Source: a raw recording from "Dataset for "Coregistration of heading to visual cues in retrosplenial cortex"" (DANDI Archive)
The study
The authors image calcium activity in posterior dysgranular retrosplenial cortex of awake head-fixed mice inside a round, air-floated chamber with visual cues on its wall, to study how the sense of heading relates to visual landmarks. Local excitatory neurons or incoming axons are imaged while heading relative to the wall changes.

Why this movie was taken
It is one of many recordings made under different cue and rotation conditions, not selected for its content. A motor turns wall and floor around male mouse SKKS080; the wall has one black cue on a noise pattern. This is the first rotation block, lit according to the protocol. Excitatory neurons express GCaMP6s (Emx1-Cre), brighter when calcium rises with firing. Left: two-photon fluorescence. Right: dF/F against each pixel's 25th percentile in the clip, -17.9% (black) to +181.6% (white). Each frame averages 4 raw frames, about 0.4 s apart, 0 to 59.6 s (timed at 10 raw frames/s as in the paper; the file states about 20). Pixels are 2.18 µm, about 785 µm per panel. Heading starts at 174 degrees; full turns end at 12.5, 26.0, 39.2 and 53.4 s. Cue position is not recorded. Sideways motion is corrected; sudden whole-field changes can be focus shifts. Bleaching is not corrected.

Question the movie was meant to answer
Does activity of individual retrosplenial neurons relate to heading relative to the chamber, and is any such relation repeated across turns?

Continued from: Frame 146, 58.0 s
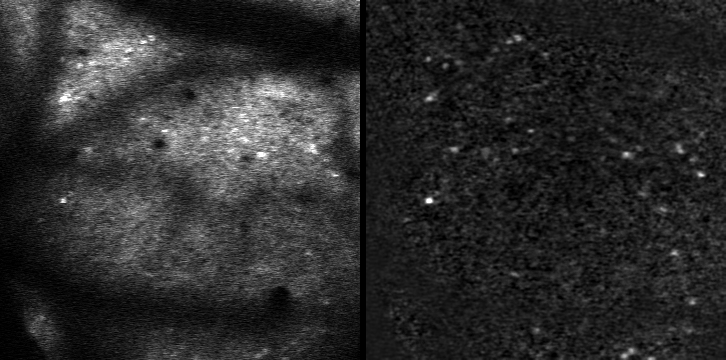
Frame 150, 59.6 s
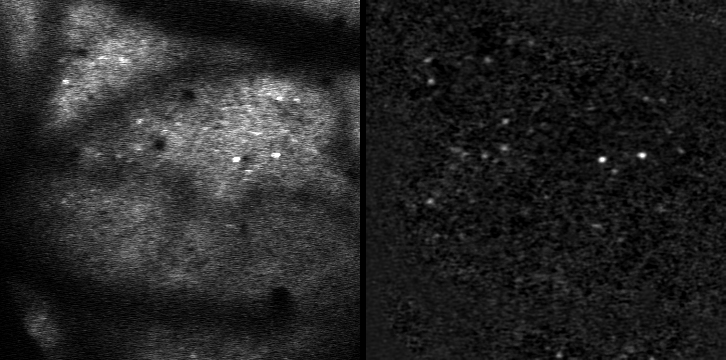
The excitatory population makes a final handover in turn five, probably just before its midpoint, from far-edge, upper-window and lower-left cells to a central group. One right-central neuron dims as a neighbour, faint at 58.8 s, brightens at 59.2 s; a second central neuron follows and both are strong by 59.6 s, while a third between them already weakens. The brightening neighbour was active around 345 degrees to just past 0 in each of the four earlier turns. Heading should be nearing 350 degrees now, so it probably adds a fifth repeat. The second neuron last fired strongly near 240 degrees, and the central neuron that switched on near 310 degrees in turns one to four stays silent. The new lower-left neuron dims after 58.8 s, and the upper window mostly fades.

Far-edge cells decline gradually, consistent with calcium clearance. Across the movie, the population passes through a partly repeated sequence once per turn: some neurons return at the same heading in four turns or more, others in two or three, and several are not tied to one heading. Controls for arousal, rotation speed and focus are still needed to say what drives the repetition.

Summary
Dysgranular retrosplenial neurons can combine landmark vision with head-direction signals from the thalamus and hippocampal formation. When an excitatory neuron fires, calcium enters and GCaMP6s brightens its soma, then fades over a second or more as calcium clears. With the head fixed, the turning wall and floor change the scene without normal vestibular signals of head turning.

Throughout the movie, activity passed between sparse sets of neurons, while neuropil varied by only about a tenth. Part of this sequence repeated each turn. One central neuron switched on at 4.4, 17.2, 30.8 and 44.0 s, always near 300 to 315 degrees. A pair at the upper edge of the central window and an upper-window neuron peaked near 8.4, 21.2, 35 and 49 s, at about 40 to 55 degrees. A quiet spell followed in every turn (about 10 to 12, 22.4 to 24, 36 to 38 and 50 to 51.5 s), between roughly 65 and 165 degrees. Other repeats were partial: turn ends recruited the upper window with different neurons, a strong lower central neuron fired only in turns one and two, and one lower-left neuron started near 200 degrees twice and near 260 degrees in turn four.

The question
Yes for the population and for a minority of neurons. When heading was predicted from the pattern of about 400 bright sites, using only the other turns as reference, the median error was 18 degrees, against about 90 by chance; none of 1,000 misaligned versions did as well. Individually, 33 sites repeated across turns at a level expected by chance in about four. A second recording of this mouse gave 35 degrees. One from the same mouse with a wall pattern repeating every 180 degrees gave chance performance, so motor rotation alone does not produce the result.

What drives the repetition is less certain. About half of the 33 sites prefer 0 to 60 degrees, where rotation slows each turn; prediction still worked, at about 30 degrees error, without cells and frames near those headings. Tissue between the cells also carried heading information, so neuropil tuning, unresolved cells or rotation-locked focus movement may contribute.

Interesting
First, some sites fire at two widely separated headings. The brighter upper-edge neuron fired near 50 degrees in four turns and also near 190 to 200 degrees in two. Rat dysgranular retrosplenial cortex has bidirectional cells, thought to combine visual and head-direction input (PMC6055052), but they arose in symmetrical rooms. I am fairly sure of the reactivation, not its cause. More turns, with the cue moved or removed, would test it.

Second, neurons with different timing are intermingled: adjacent cells can start about 0.8 s apart, and activity correlation between sites showed no trend with distance beyond about 50 µm. This fits a salt-and-pepper map. I am moderately sure; neuropil-corrected single-cell tracking would test it.

Third, the quiet spell recurs in all four turns. Few neurons may prefer those headings, or arousal may dip at that phase. I am fairly sure it recurs and unsure why. Pupil and movement recordings, with reversed rotation and darkness, could separate these.

